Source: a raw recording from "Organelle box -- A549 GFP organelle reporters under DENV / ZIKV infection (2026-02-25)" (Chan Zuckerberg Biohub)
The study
Live human A549 lung adenocarcinoma cells, each well carrying one GFP-tagged organelle marker, were imaged in 3D every 6 h on a spinning-disk confocal in two uninfected wells, one Dengue-infected well and one Zika-infected well.

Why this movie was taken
It is one field of an uninfected control well (B5) for the Golgi marker; other fields cover the same well, a second control well (A5) and the infected wells (C5, D5). Fields were not chosen for what they show, and fields of one well may overlap. Left panel: GFP-tagged GOLGA2 (Golgi apparatus), maximum projection that may not span the full cell depth, gamma 0.7, fixed contrast; the brightest parts can saturate. Only a minority of cells on the plate appear to carry the tag, so faint signal in other cells need not be Golgi. Right panel: label-free phase of the same field, one plane. 0.352 µm per pixel. Only 4 frames, at 0, 6, 12 and 18 h after the first frame; cells can move, divide or detach unseen between frames. No correction for bleaching, drift or focus. No virus was added to this well.

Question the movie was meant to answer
Without infection, do the tagged Golgi's shape, position and brightness, and the cells' number, shape and arrangement, change over 18 h, and if so how?

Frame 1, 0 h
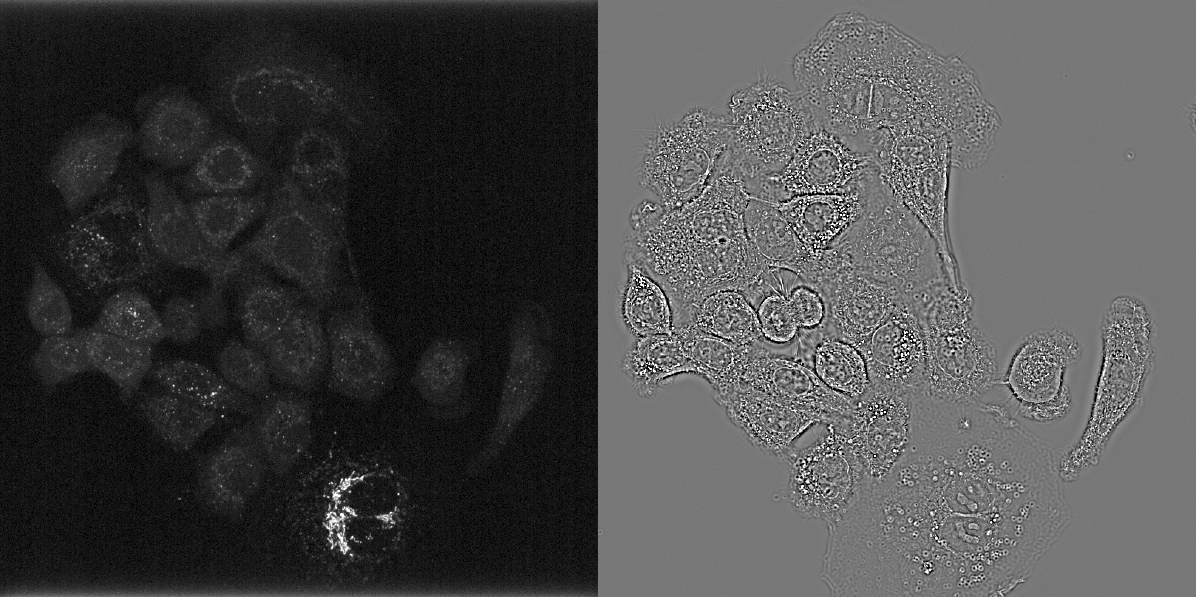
A549 cells, a lung adenocarcinoma line, are growing here as a loose epithelial island, with GM130 (GOLGA2) reporting the Golgi in the few that carry the tag. GM130 is a cis-Golgi matrix protein that helps tether incoming vesicles and link stacks into a ribbon. From other work, microtubules and dynein gather that ribbon near the nucleus, and it is dismantled at mitosis and rebuilt afterward. Flaviviruses mature through the Golgi, so this uninfected well tests how much the organelle and the cells change on their own over 18 h.

Only one cell is clearly tagged: a very large, thinly spread cell at the island's lower edge. Its Golgi is an extensive ribbon of interlinked tubules and patches, hugging one side of two dark nuclear areas and running between them, with small puncta scattered outward. Phase also suggests two nuclei, so this cell is probably binucleate, perhaps after failed cytokinesis. Its ribbon looks interphase-like, not mitotically dispersed.

The neighbours show dim haze and dots, possibly autofluorescent lysosomes or very weak tag, so their Golgi cannot be judged. Most are flat and attached. A rounded pair within the island may be recent daughters, though rounding before detachment is also possible, and two cells lie apart in open space.

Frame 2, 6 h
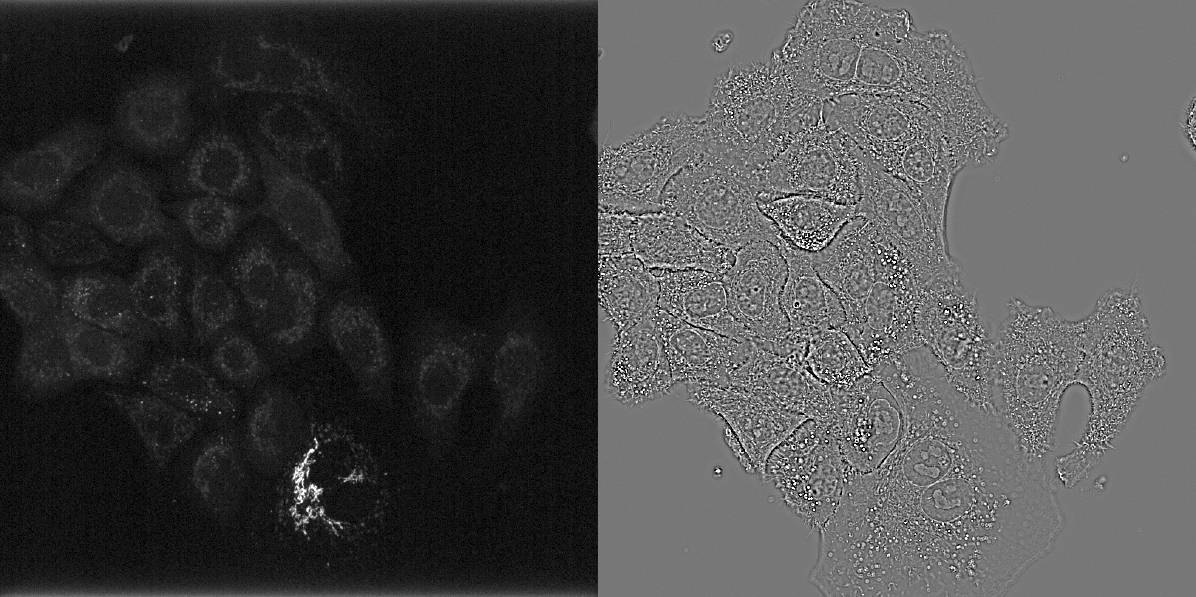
The tagged cell keeps its interphase Golgi ribbon while its two nuclei begin to turn and move. The axis joining the nuclei has rotated by about 25 degrees, the pair has shifted about 16 µm toward the neighbouring cells, and the main GM130 mass has swung about 15 degrees in the same sense, so it still hugs the same side. Much of the apparent rearrangement therefore looks like nuclei and Golgi turning together, probably coupled through microtubules. On top of that, the arm over one nucleus has shortened a little, and the ribbon's other end, which already ran beside the second nucleus, has frayed into branches. The patch in the cleft, joined to the mass by only a faint strand at 0 h, now looks detached, though a thin link could lie below detection or outside the projection. Constant fission, fusion and microtubule-based transport could explain these local changes.

Around it, the cells have spread and tightened their contacts. The two isolated cells now touch each other and the island's edge, leaving a notch between them. Flat cells occupy the rounded pair's area, which fits daughters respreading after division, though their identities cannot be traced across the gap.

The neighbours' dim signal is now more perinuclear, with darker nuclei and fewer bright dots. Flattening or a focus difference could explain this; it does not establish Golgi change.

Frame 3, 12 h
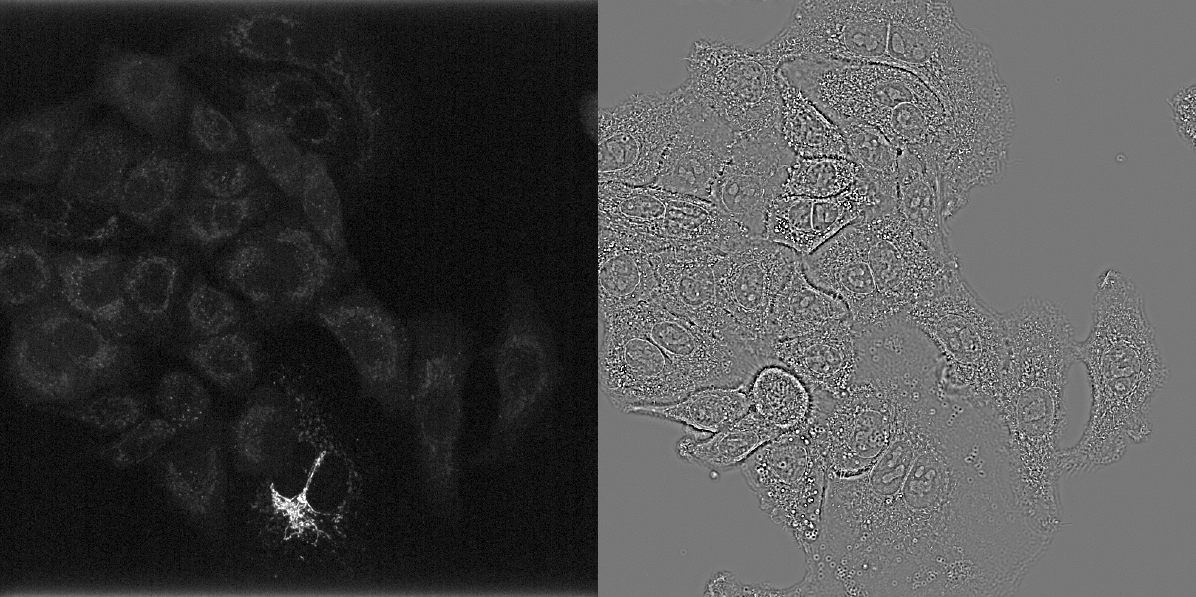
The tagged cell keeps turning its nuclei and Golgi together while gathering the ribbon into a denser mass. The nuclear axis has rotated by about another 45 degrees in the same sense, bringing the two nuclei more nearly side by side, and the main GM130 mass has swung about 50 degrees with them, so the nuclei, centrosome and Golgi probably rotate as a microtubule-linked unit. The bright Golgi area is almost unchanged but packed more tightly, which points to gathering more than loss. A straight arm joined to the mass runs through the cleft between the nuclei. It may incorporate the patch that looked detached at 6 h, but a new extension is equally possible. Fine branches and a faint trail of puncta reaching toward the island argue against mitotic dispersal; the puncta could be outlying Golgi elements or transport carriers.

Neighbours keep remodelling. One cell at the island's lower edge has rounded beside two elongated cells, through mitotic entry or loosening adhesion; no chromosomes are resolved. Deeper in the island, a compact cell that showed one nucleus at 6 h appears to hold two, pressed together along a straight line; this fits a division between frames, with cytokinesis either incomplete or leaving daughters still tightly apposed. The two formerly isolated cells have narrowed their original contact to a bridge but met again at their other ends, so their open notch is now an enclosed gap. The neighbours' haze remains perinuclear and uninformative about Golgi.

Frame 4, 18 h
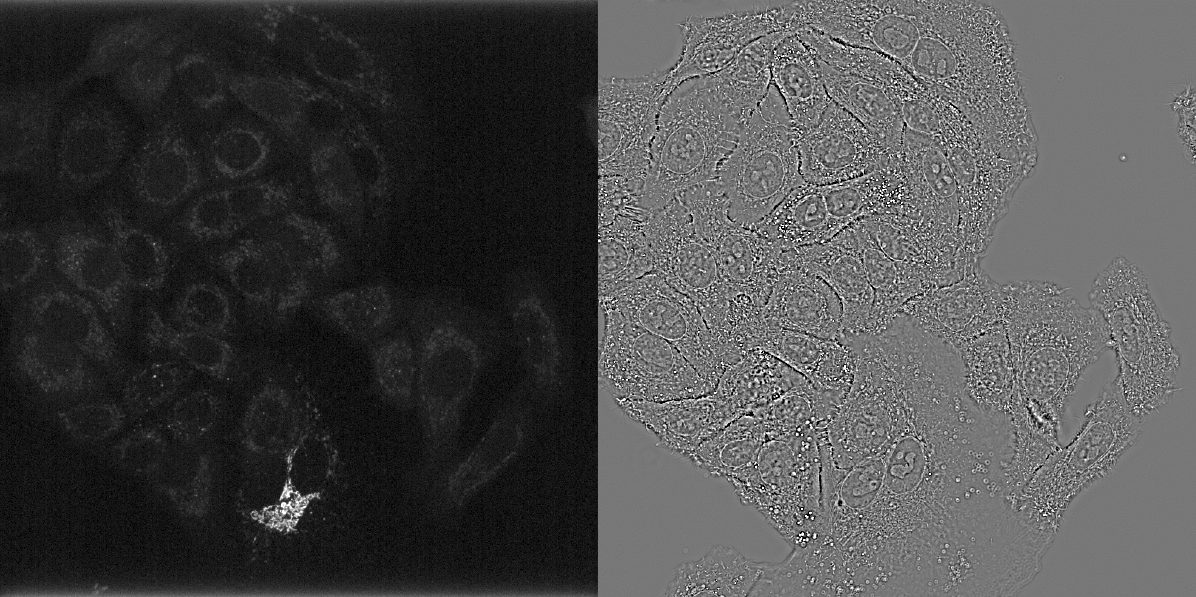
The tagged cell continues to consolidate its Golgi while its nuclei keep turning. The nuclear axis has rotated by roughly another 45 degrees, but the GM130 mass has swung only about 25, so the two stay on the same side of each other while slipping slightly; their coupling is not rigid. GM130 now fills a compact, broad mesh of thick, looping elements beside the nuclei, while the arm in the cleft has become thinner and patchier and the long trail of puncta has shrunk. The mass is more tightly packed than at 12 h with no loss of bright area. In other work dynein carries outlying Golgi elements toward the cell centre (PMC4113106), and such gathering, with membrane fusion, probably acts here. Small ring-like profiles could be swollen cisternae or simply loops of ribbon.

The neighbours have probably proliferated. Where one cell lay at the island's inner edge, two smaller cells now sit, and a second cell has appeared below the outlying one across the gap; division explains both, though migration is possible. The compact cell with two apposed nuclei still shows both, without a clear boundary between them, so it may be binucleate. Flat cells occupy the rounded cell's place, which fits mitosis and respreading better than death.

Without virus, then, this one ribbon reshapes and compacts substantially yet remains perinuclear, so such changes alone would not indicate infection.

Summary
GM130 links cis-Golgi stacks into a ribbon, which other work shows is held near the nucleus by microtubules and dynein (PMC4113106) and rebuilt by constant fission and fusion. In this uninfected A549 island, one very large, probably binucleate cell shows that ribbon clearly. At 0 h it curves along one side of two nuclei, with arms around and between them. The nuclei then turn steadily in one sense, by about 25 degrees by 6 h and 45 more in each later interval, nearly 120 degrees in all. The Golgi mass follows by about 90 degrees, lagging most by 18 h. Meanwhile the ribbon gathers: the patch in the cleft looks detached at 6 h, a straight arm fills the cleft at 12 h, and by 18 h the mass is a compact mesh with a thinner, patchier arm. The ribbon never looks mitotically dispersed at these times.

The neighbours flatten and tighten contacts by 6 h. Rounded cells at 0 and 12 h are replaced by flat ones in the next frame, consistent with division. Two cells apart at 0 h touch at 6 h, enclose a gap by touching at both ends at 12 h, and have additional cells nearby by 18 h.

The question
This movie answers it partly. Yes, the tagged Golgi changes without infection: all four frames show its ribbon reshaping, turning with the nuclei and compacting. The spread of its bright signal around its centre falls from about 10 to 7 µm while its bright area barely changes, so the membrane appears repacked more than lost, and it remains perinuclear. It stays bright, but saturation, bleaching and projection depth prevent a reliable brightness trend.

The neighbours change shape and arrangement most clearly between 0 and 6 h. Cells cover about 55% of the field at 0 h and 76% at 18 h through spreading, probable division and entry at the edges. Their number probably rises, but cells crossing the field edge and 6 h gaps prevent a firm count. One tagged, unusually large cell cannot define normal Golgi behaviour in this well: in another field of it, most tagged cells hold smaller, compact clusters beside the nucleus from the start. The neighbours' dim signal cannot be read as Golgi. In other cell lines Dengue and Zika expand and disperse GM130 (PMC8648732), the opposite of the gathering seen here.

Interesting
1. The tagged cell's two nuclei seem to share one Golgi mass, which follows them through a turn of nearly 120 degrees but lags by about 25 (0 to 18 h). A single centrosome cluster might organise both. I am fairly sure of the turn, because distinctive nucleoli identify each nucleus from 6 h onward, and unsure of the cause. Centrosome and microtubule labelling with imaging every few minutes, with and without dynein inhibition, would test this.

2. Golgi occupies the cleft between the nuclei in every frame: a patch on a faint strand at 0 h, an apparently detached patch at 6 h, and a continuous arm at 12 and 18 h. Microtubules may run through the cleft, or the nuclei may simply squeeze the ribbon there. The arm is clear; its mechanism is a guess. Full-depth imaging with a microtubule label, then brief nocodazole treatment and washout, could separate these.

3. Other cells may also be binucleate. A large, spread cell at the island's upper edge holds two apposed nuclei from 0 h, and a compact cell inside the island appears to go from one nucleus at 6 h to two at 12 and 18 h. Failed cytokinesis could explain both; cell fusion, closely overlapping cells or apposed daughters remain possible. I am moderately sure of the first and less sure of the second. Membrane and DNA labels would confirm binucleation, and frequent imaging through mitosis would show its origin.

